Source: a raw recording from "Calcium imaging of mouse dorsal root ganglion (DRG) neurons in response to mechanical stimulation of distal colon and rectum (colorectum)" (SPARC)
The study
Colorectum, spinal nerves and attached T12 to S1 DRGs were removed together and kept in warm Krebs solution. The colorectum was distended, sheared by fluid flow or given chemicals while one whole DRG was imaged, to characterise colorectal afferents and locate them among the DRGs.

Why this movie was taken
It is one of many recordings across mice, ganglia and stimuli. It shows an L1 DRG of a male mouse, 18.1 weeks, zymosan group. The stimulus, read from the file name, is mucosal shear (20-30 ml/min in the study); onset times are not recorded. "Lyr2" is not explained, perhaps a focal layer. VGLUT2 sensory neurons express GCaMP6f (brighter when calcium rises); widefield. Only a small share of a ganglion's neurons serve the colon. Top: fluorescence, reduced in size. Bottom: same field, aligned, each spot's rise over baseline relative to its surroundings (black none, white 4%), lightly smoothed; it hides field-wide changes, and focus shifts, movement, debris or dust can light it up. 175 frames, about 35 s (timed from this mouse's other recordings), one in 12 of 2100 kept, so brief events can be missed. Scale not recorded.

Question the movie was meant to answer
Do any neurons in this ganglion change calcium during colorectal mucosal shear, and if so which and when?

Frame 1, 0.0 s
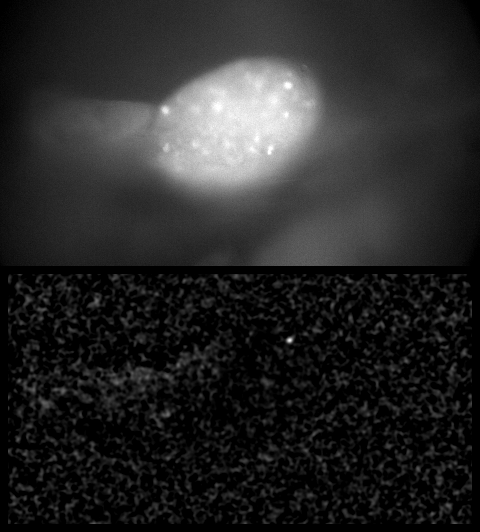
This L1 dorsal root ganglion houses the cell bodies of sensory neurons whose axons run out to peripheral tissue and centrally into the spinal cord. The oval body is the ganglion, and the paler band joining one end is probably an attached nerve or root. When flow shears the colonic mucosa, mechanosensitive endings can depolarise and fire. Spikes reaching the soma open voltage-gated calcium channels, and GCaMP6f in VGLUT2 neurons brightens, decaying more slowly than the spikes themselves. The test is whether any soma here reports shear; most L1 neurons serve other targets, so few should respond. Zymosan is typically used to inflame the colon and can sensitise afferents, but one recording cannot show that.

At the start, most of the ganglion is quiet. The bright somata scattered over a diffuse glow reflect resting calcium, reporter level and focal depth, not necessarily firing. One compact spot is already above baseline, toward the end away from the nerve and close to a bright soma. It may be a neuron with raised calcium, either spontaneously active or already driven, though displacement of a bright cell could mimic this. The faint haze along the nerve and ganglion edge is more likely movement or focus than conduction. Later frames must show whether the spot decays or recurs in place.

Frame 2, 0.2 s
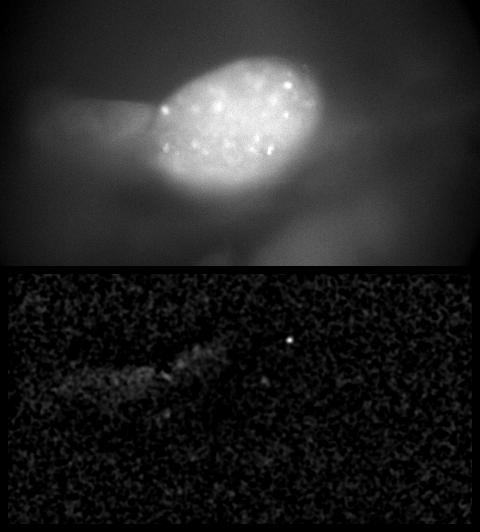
The neuron flagged at the start still holds raised calcium. Its signal stays compact, round and in the same place, beside but separate from the bright soma at the end away from the nerve. That favours a real cell over displacement of its bright neighbour, which would more likely leave a crescent on one edge, though a fixed focus difference is not excluded. A fifth of a second is too short to tell ongoing firing from the slow tail of an earlier burst, as somatic calcium clears gradually, so a link to shear remains open.

No other soma clearly joins it. The short streak at the nerve junction lies on a bright soma there and is elongated, as a slight shift of that cell would produce. The haze again follows the nerve and adjoining ganglion margin, supporting movement or focus over axonal activity. Two faint patches within the ganglion are too weak to call responses.

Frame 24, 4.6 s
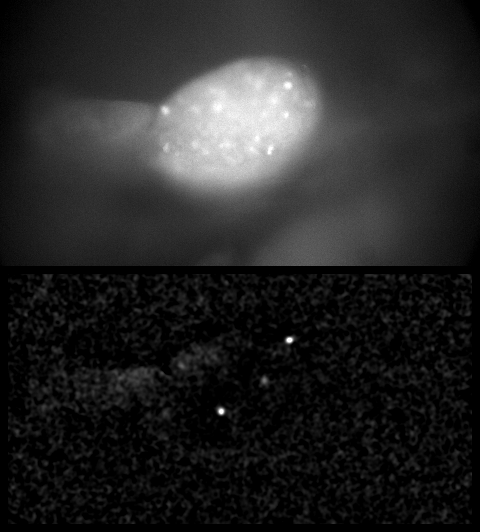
A second neuron has now become active. In the half of the ganglion opposite the first cell, beside a soma with resting glow, a compact round signal appears at about 3.6 to 3.8 s and is much stronger by 4.6 s. A rise within about a second, in one cell-sized spot while its neighbours stay flat, fits a burst of spikes driving calcium entry faster than the soma can clear it; movement would have shifted nearby somata too, and the ganglion stays almost still over these seconds.

The first neuron dimmed until about 1.8 s, then brightened again within a second and stayed high. This re-rise argues against the decaying tail of one earlier burst and suggests renewed firing. The two cells rose at different times, so shear could be recruiting them separately, or either could be spontaneously active; without an onset time this stays open.

One of the two faint patches, between these cells, has persisted and slightly strengthened, perhaps a weakly active or deeper neuron. The haze along the nerve stays in place without travelling.

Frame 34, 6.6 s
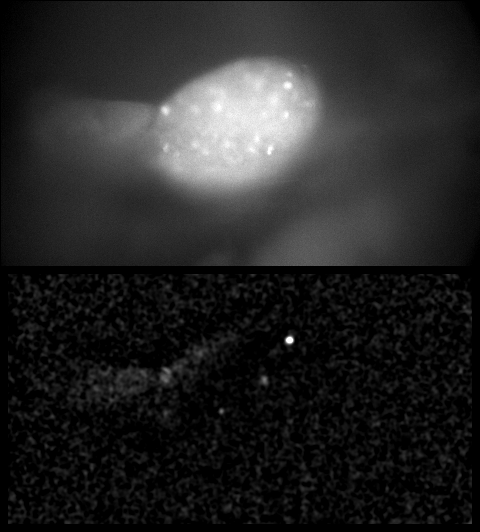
The whole preparation starts to shake. After five still seconds, nerve and ganglion jolt together between frames from about 5.4 s, several times more than before. Flow starting in the attached colon could tug the tissue like this, and other shear recordings of this ganglion begin shaking at nearly the same time, so shear has probably just begun, though pump vibration or handling could do the same. No new neuron switches on with it.

The second neuron, which fired before the shaking, is clearing its calcium: its signal falls from about 5 s to a third of its peak by 6.6 s, with no re-rise. In DRG somata this reporter usually returns to baseline one to two seconds after spiking (PMC6513768), so this fits a short burst, perhaps with a few late spikes. Because it fades while the first neuron does not, a general focus change is an unlikely cause.

The first neuron climbs further, from about 8% above rest at 4.6 s to nearly 12% by 6.4 s in the direct fluorescence, so it is probably receiving repeated spikes. Its climb begins just before the shaking.

The weak patch persists. The bright soma at the nerve junction lights up unevenly from 6.2 s as the shaking grows, so slight displacement is likelier than a third response.

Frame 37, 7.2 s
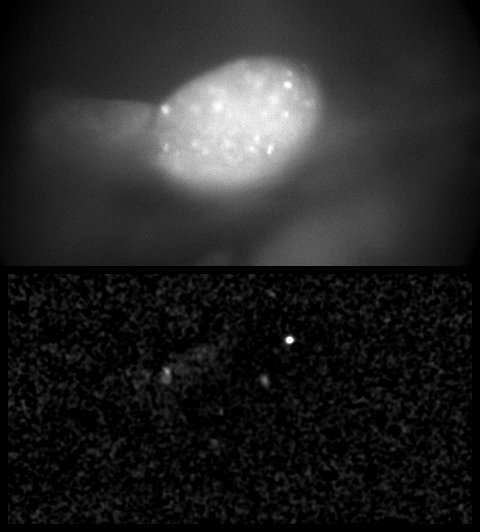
The second neuron has nearly finished clearing its calcium: about a sixth of its peak remains at 7.2 s, with no re-rise. The transient has lasted some three and a half seconds from its appearance, which fits one short burst followed by calcium extrusion and uptake. The first neuron remains strongly raised, so its firing has probably continued, though a signal at the display ceiling could hide partial decay.

The haze fades along the nerve first and then along the ganglion margin. Tissue shifting or refocusing explains this better than axonal activity, since conduction would cross the field far faster, and the preparation is shaking more strongly over these frames. The soma at the nerve junction keeps its uneven signal as the haze clears, so a weak calcium rise there is harder to exclude, but its elongated shape on the edge of a bright cell still favours slight displacement. The weak patch between the two neurons persists. No new neuron clearly joins.

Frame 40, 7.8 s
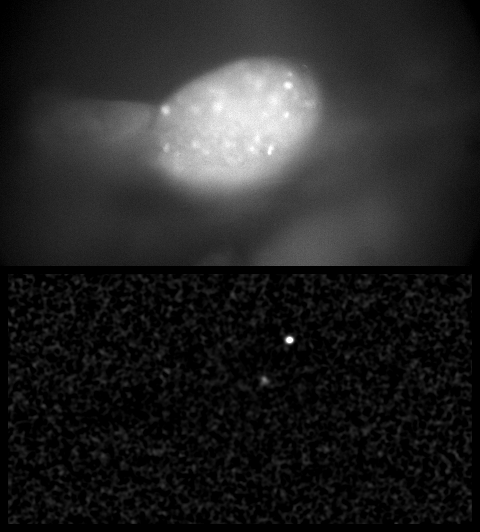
The soma at the nerve junction was probably never a responder. Its uneven signal peaks at about 7.2 s and falls below half by 7.8 s, as the haze along the neighbouring ganglion margin disappears over the same frames. A calcium rise in one neuron should not keep time with the tissue around it, and the second neuron needed over a second to lose half its signal, whereas this cell does so in about half a second. Displacement or refocusing of that end of the shaking ganglion explains both better, although a faint remnant stays at the soma's edge.

The first neuron stays strongly raised through this change, so its signal does not depend on that shift. In the direct fluorescence it has eased by only about a tenth since 6.4 s, too slowly for clearance alone, so spikes probably still arrive. The weak patch also persists, which makes a weakly active or out-of-focus neuron somewhat more likely. The second neuron is close to baseline, and no new cell joins.

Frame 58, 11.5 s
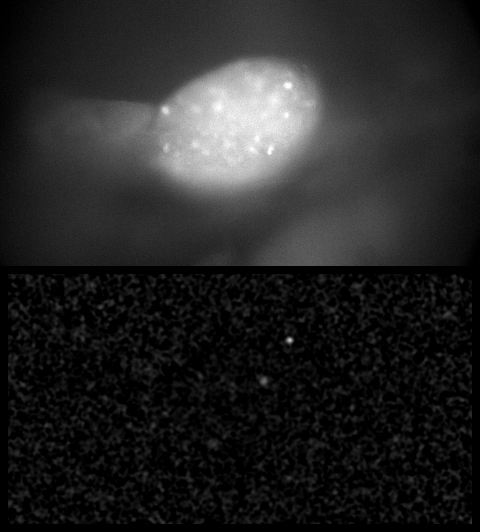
The first neuron is now clearing its calcium, so its firing has probably slowed sharply or stopped. Its small soma, distinct beside the bright resting soma at 7.8 s, has almost merged into the ganglion glow in the direct fluorescence by 11.5 s, falling from about 10% above rest to 4% without a re-rise. The bright neighbour barely changes, which argues against a general focus shift, although the preparation is still shaking.

This decline is much slower than the second neuron's: the first neuron takes about four seconds to lose half its peak signal, the second little over one. A dwindling spike rate, a larger calcium load or saturated buffers could produce that. The neuron was already active before the shaking began and quietens while it continues, so adaptation to shear or a spontaneous burst finishing would look alike.

The weak patch dims only slightly, so it does not follow this cell. The second neuron stays quiet and no new cell clearly joins.

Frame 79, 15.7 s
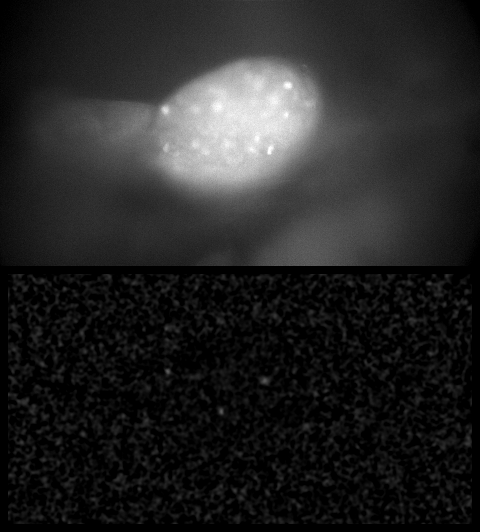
The second neuron has probably fired again. A compact signal in the place where it was active earlier, beside the soma with resting glow, is absent at 13.7 s, strong at 14.3 and 14.9 s, and down to about two-fifths of its peak by 15.7 s. The fast rise and slower fall in one cell-sized spot fit another short burst of spikes and calcium clearance, about ten seconds after the first. A repeat in place makes a real neuron more convincing. The first burst came before the ganglion began to shake and this one comes during it, so the bursting does not need whatever drives that movement, probably the flow; spontaneous bursting fits both.

The first neuron finishes clearing its calcium, with small flickers near 13.9 and 14.7 s that could be a few last spikes, and sinks into the background after about 15 s. The two cells are mainly active at different times, which argues against one shared, synchronous drive.

The weak patch dims a little, more like a slow offset than spiking. The faint mark at the nerve-junction soma, growing from about 14.9 s, again sits at that cell's edge and is probably slight displacement.

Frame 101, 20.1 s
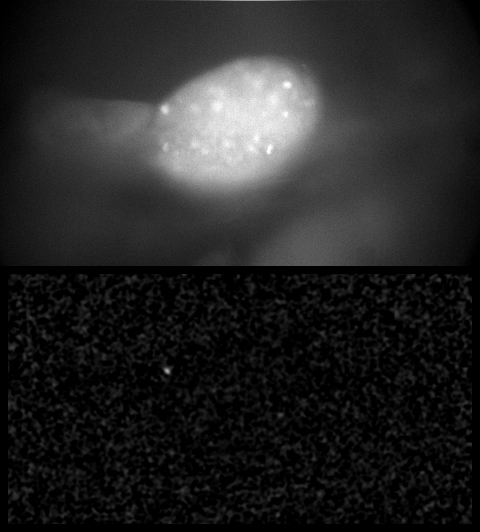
A third neuron probably becomes active. At the end away from the nerve, beside a pair of bright somata and more than ten soma widths from the first neuron, a compact signal appears at about 18.1 s, peaks at 18.5 to 18.7 s and sinks to a weaker level that persists to 20.1 s. A few spikes could do this, but it is small and needs a repeat. It comes about thirteen seconds after the shaking began, late for a direct response if the shaking marks flow.

The first neuron stays silent. The second has finished clearing its calcium by about 17 s and does not re-fire, so its second burst was brief too, and smaller than its first.

At the nerve junction, the bright soma's mark strengthens gradually from about 17 s, becomes compact by 18.7 s and holds to 20.1 s. A slow calcium rise in an abutting cell cannot be dismissed. Still, the mark lies off-centre on an unusually bright soma, which shifts slightly toward that side as it grows, so displacement seems likelier. The weak patch between the first two neurons fades over the same seconds, which leaves it a doubtful neuron.

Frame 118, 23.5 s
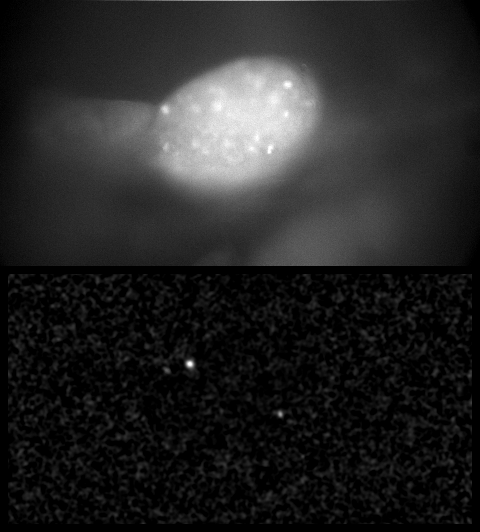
A fourth neuron switches on. In the nerve-side half of the ganglion, near the margin and well away from the second neuron, a round, cell-sized signal appears at about 21.3 s and climbs through to 23.5 s. A rise lasting about two seconds is slower than the second neuron's bursts, so spikes are probably still arriving and adding calcium faster than the soma clears it. It begins some sixteen seconds after the shaking did, so neither a prompt response to flow nor coupling to each jolt explains it well; slow recruitment or spontaneous firing remain.

The third neuron, at the end away from the nerve, brightens again at 20.7 to 20.9 s, dims to a trace by 22.5 s and returns by 23.5 s. That supplies the repeat I asked for and favours brief, weak firing, though small movements of its bright neighbours could do the same. The first neuron stays silent and the second shows at most a trace.

The nerve-junction mark weakens while the fourth neuron brightens, and at 22.9 s a faint arc follows the adjoining margin. Slight displacement therefore remains the better explanation there.

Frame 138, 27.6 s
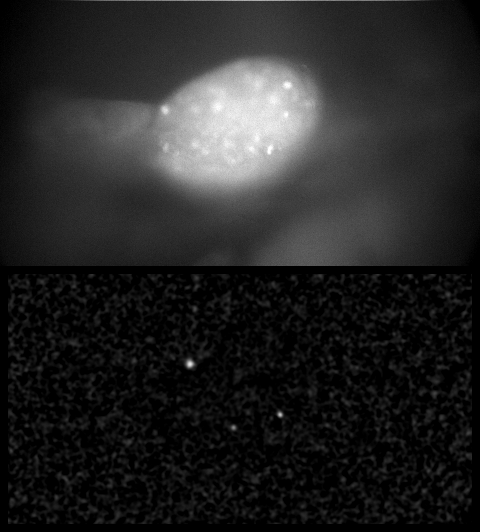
The third and fourth neurons are now active together for several seconds. The third neuron climbs from 23.5 s, is strong from 24.9 to about 26.5 s, and dims by 27.6 s. This smooth rise and fall in one small soma, beside bright neighbours that show no signal, makes calcium entry from spikes much likelier than the pulsed movement I allowed for at 23.5 s.

The fourth neuron holds its calcium high until about 27 s, then begins to clear it. Some three seconds at a plateau after its rise imply that spikes kept arriving, because this reporter otherwise decays within a second or two in DRG somata (PMC6513768). The overlap and near-simultaneous decline leave a shared drive such as flow possible, though the onsets differed by about three seconds and chance overlap would look alike.

The second neuron shows only a weak rise, near 26 s. A separate faint spot a few soma widths from it flickers at 24.1 s and is clearest at 27.6 s; it is compact and stays in place, so a weakly active neuron is possible. The first neuron stays silent. The nerve-junction mark fades out by about 27 s.

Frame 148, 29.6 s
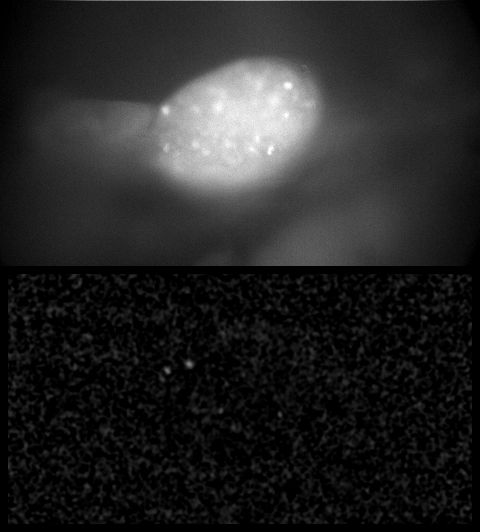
The shaking of the whole preparation stops at about 27.8 s, so the flow has probably been switched off. The third and fourth neurons had both begun to dim a second or so earlier, so their recovery does not simply follow it.

Both are clearing calcium but recover at different rates. The third neuron falls to a trace by about 29.2 s, whereas the fourth fades gradually and still holds about two-fifths of its peak at 29.6 s. A larger calcium load from its longer event could explain that, as could a few late spikes. Their declines are less matched than I implied at 27.6 s, so coinciding ends say little about a shared drive.

The faint spot near the second neuron fades with the third neuron, never becoming a strong transient. As it goes, a trace returns at the second neuron's own site by 29.6 s.

At the nerve junction, weak streaks at 29.0 s become a small two-part mark by 29.6 s along the edge of the bright soma. That split shape again fits slight displacement better than a neuron firing.

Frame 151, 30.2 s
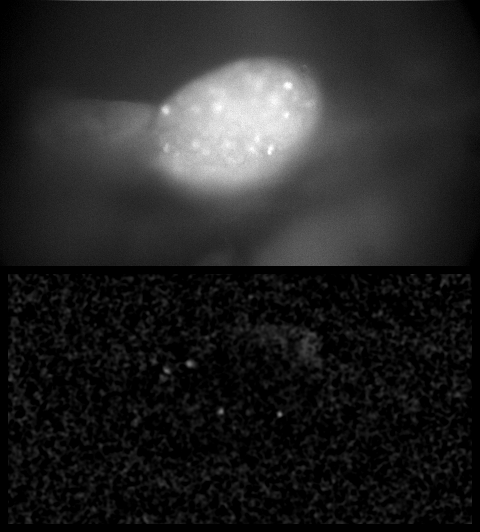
Two neurons may be firing weakly again. The third neuron, at the end away from the nerve, is a trace at 29.6 s and strengthens through 30.2 s, and the second neuron's site brightens alongside it. A few renewed spikes in each could do this. They could share an input, but the second neuron's earlier bursts came while the third was silent, so a constant common drive is unlikely. The shaking has stopped, so if it marked the flow, these rises begin after flow ended.

Slow movement is still a rival, because haze spreads along the ganglion margin at the end away from the nerve over these frames. It spans an area much larger than one soma, which fits settling or refocusing better than a group of neurons firing.

The fourth neuron's clearance stalls for about half a second, from 29.6 s, and its signal becomes slightly elongated, so a few late spikes or slight displacement may be masking further decay. The irregular nerve-junction mark persists along one edge of its soma, still unlike a clear response.

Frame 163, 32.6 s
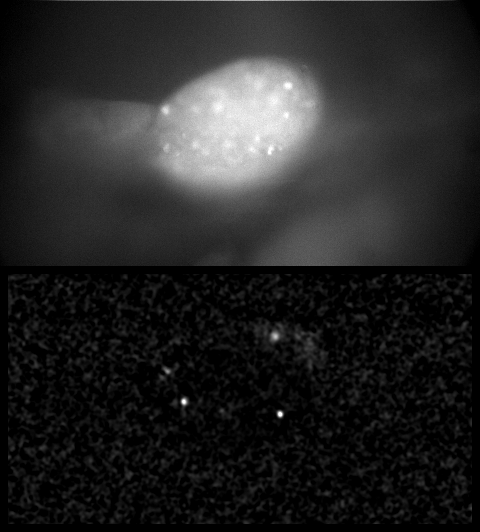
A fifth neuron has probably begun firing. In the nerve-side half of the ganglion, a compact, soma-sized signal barely present at 30.2 s appears clearly at 30.6 s, is strong by 31.0 s and stays high to 32.6 s, when a small soma also shows there in the direct fluorescence. A fast rise followed by a plateau fits a spike burst with continued firing.

The third neuron climbs to a strong signal by 31.8 to 32.2 s, so its return was real activity. The second neuron gives a weaker transient that peaks at about 31.0 s and fades while the third still rises, which separates the two sites and weakens the shared input or movement I raised at 30.2 s. The fourth neuron has almost finished clearing its calcium by 32.6 s.

From 31.8 s a rounder, blurred spot emerges within the marginal haze, perhaps a deeper neuron, though refocusing there could mimic one. These rises start two to four seconds after the shaking ended. If that marked the flow, ongoing shear is not driving them; delayed firing as the colon relaxes, or spontaneous activity, could be. The nerve-junction mark dims, still irregular.

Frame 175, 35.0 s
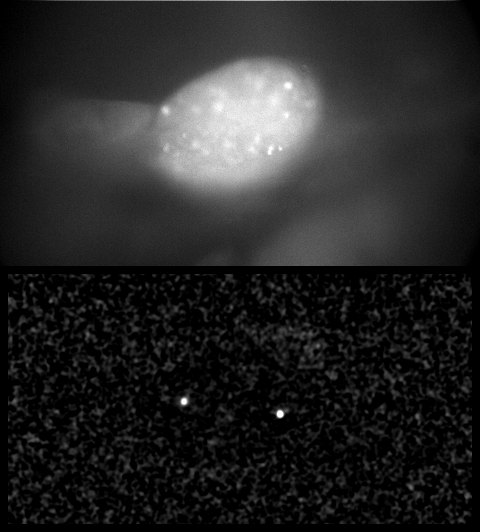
Two neurons fire new bursts as the recording ends. The third neuron partly clears its calcium by 33.4 s, then climbs to its strongest signal of the movie, nearly 14% above rest at 35.0 s, when its small soma stands out in the direct fluorescence. The fifth neuron falls to a little over half of its earlier level by 34.2 s and is strong again by 34.6 s. Their low points differ by more than half a second, which argues against a shared movement, and the fifth cell's re-rise in place makes it a convincing neuron.

The blurred marginal spot fades between 33.0 and 33.8 s while the surrounding haze persists, so a two-second transient in a deeper neuron is more plausible than I allowed. The nerve-junction mark also disappears. The first, second and fourth neurons are quiet.

Overall, five neurons probably fire, largely independently: before, during and after the shaking that probably marks the flow. None switches on as it starts, and the strongest late bursts follow its end. Spontaneous activity, perhaps sensitised, fits this better than direct drive by shear, but slow or delayed recruitment of some colonic afferents is not excluded.

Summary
Colonic stretch- and shear-sensitive endings send spikes to somata in ganglia such as this L1 DRG, where calcium entry brightens GCaMP6f and then clears over seconds. Five well-separated neurons were probably active here.

- First neuron, far end: raised at 0.0 s, peak near 6.4 s (about 12% above rest), gone after about 15 s, never re-fires.
- Second neuron, mid-ganglion: bursts at 3.6 to 8 s and 13.8 to 17 s, a weak rise near 26 s and another transient peaking at 31 s.
- Third neuron, far end beside a pair of bright somata: weak pulses from 18.1 s, strong at 25 to 26.5 s, strong again from 31.8 s and strongest at 35.0 s.
- Fourth neuron, nerve side near the margin: one long event from 21.3 to about 33 s.
- Fifth neuron, nerve side: from about 30.4 s, partial dip at 34.2 s, strong at 35.0 s.

A faint spot near the second neuron (24 to 29.5 s) and a blurred marginal spot (31.8 to 33.8 s) may be two more, weak or deep. The nerve-junction mark follows slight shifts of a bright soma, and the weak patch and haze are not convincing responses.

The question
Partly answered. Some neurons clearly change calcium, but none is shown to respond to shear. Onset was not recorded, yet the whole preparation shakes from about 5.4 to 27.8 s. Two other shear recordings of this ganglion shake over nearly the same window, and a distension recording instead moves in steps, so this probably marks the flow. A shear recording from another mouse showed no shaking, so that is an inference.

Against that window, the first two neurons were active before it, no neuron switched on as it began, the third and fourth started about 13 and 16 s into it, and the fifth started after it. Signals at the sites of the first and fourth neurons also appear in a distension recording at the same layer, and at those of the third and fifth in another. Ongoing or spontaneous activity therefore fits better than direct drive by shear. Mucosal afferents are generally silent at rest and answer stroking with a brief burst (PMC6288476), unlike most events here. Slow or delayed recruitment of the third and fourth remains possible. Most visible somata showed no clear change, though brief, weak or field-wide changes could be missed.

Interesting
1. Activity passes between neurons. The first neuron is strong at 7.2 s but silent at 35.0 s, when the third and fifth are strong. Different thresholds, adaptation or chance bursting could explain this. I am sure of the turnover, not its cause. Repeated timed shear with no-flow periods would test whether the order recurs.

2. Clearance differs between neurons. The second neuron lost half its peak in little over a second, the first in about four, and the fourth stayed raised for over ten seconds. In DRG somata this reporter usually recovers within one to two seconds of a spike (PMC6513768), so the slow cells probably kept firing; calcium handling could also differ. I am fairly sure of the difference. Full-rate traces with counted nerve-evoked spikes would separate firing from clearance.

3. Active neurons look small and dim at rest. The first, third and fifth stand out only when active, while bright somata stay steady. Most colorectal DRG neurons are small or medium in diameter (PMC6513768), but so are many others, and depth or reporter level could explain the dimness. I am unsure of cell type. Colonic retrograde tracing with size and marker staining would test it.

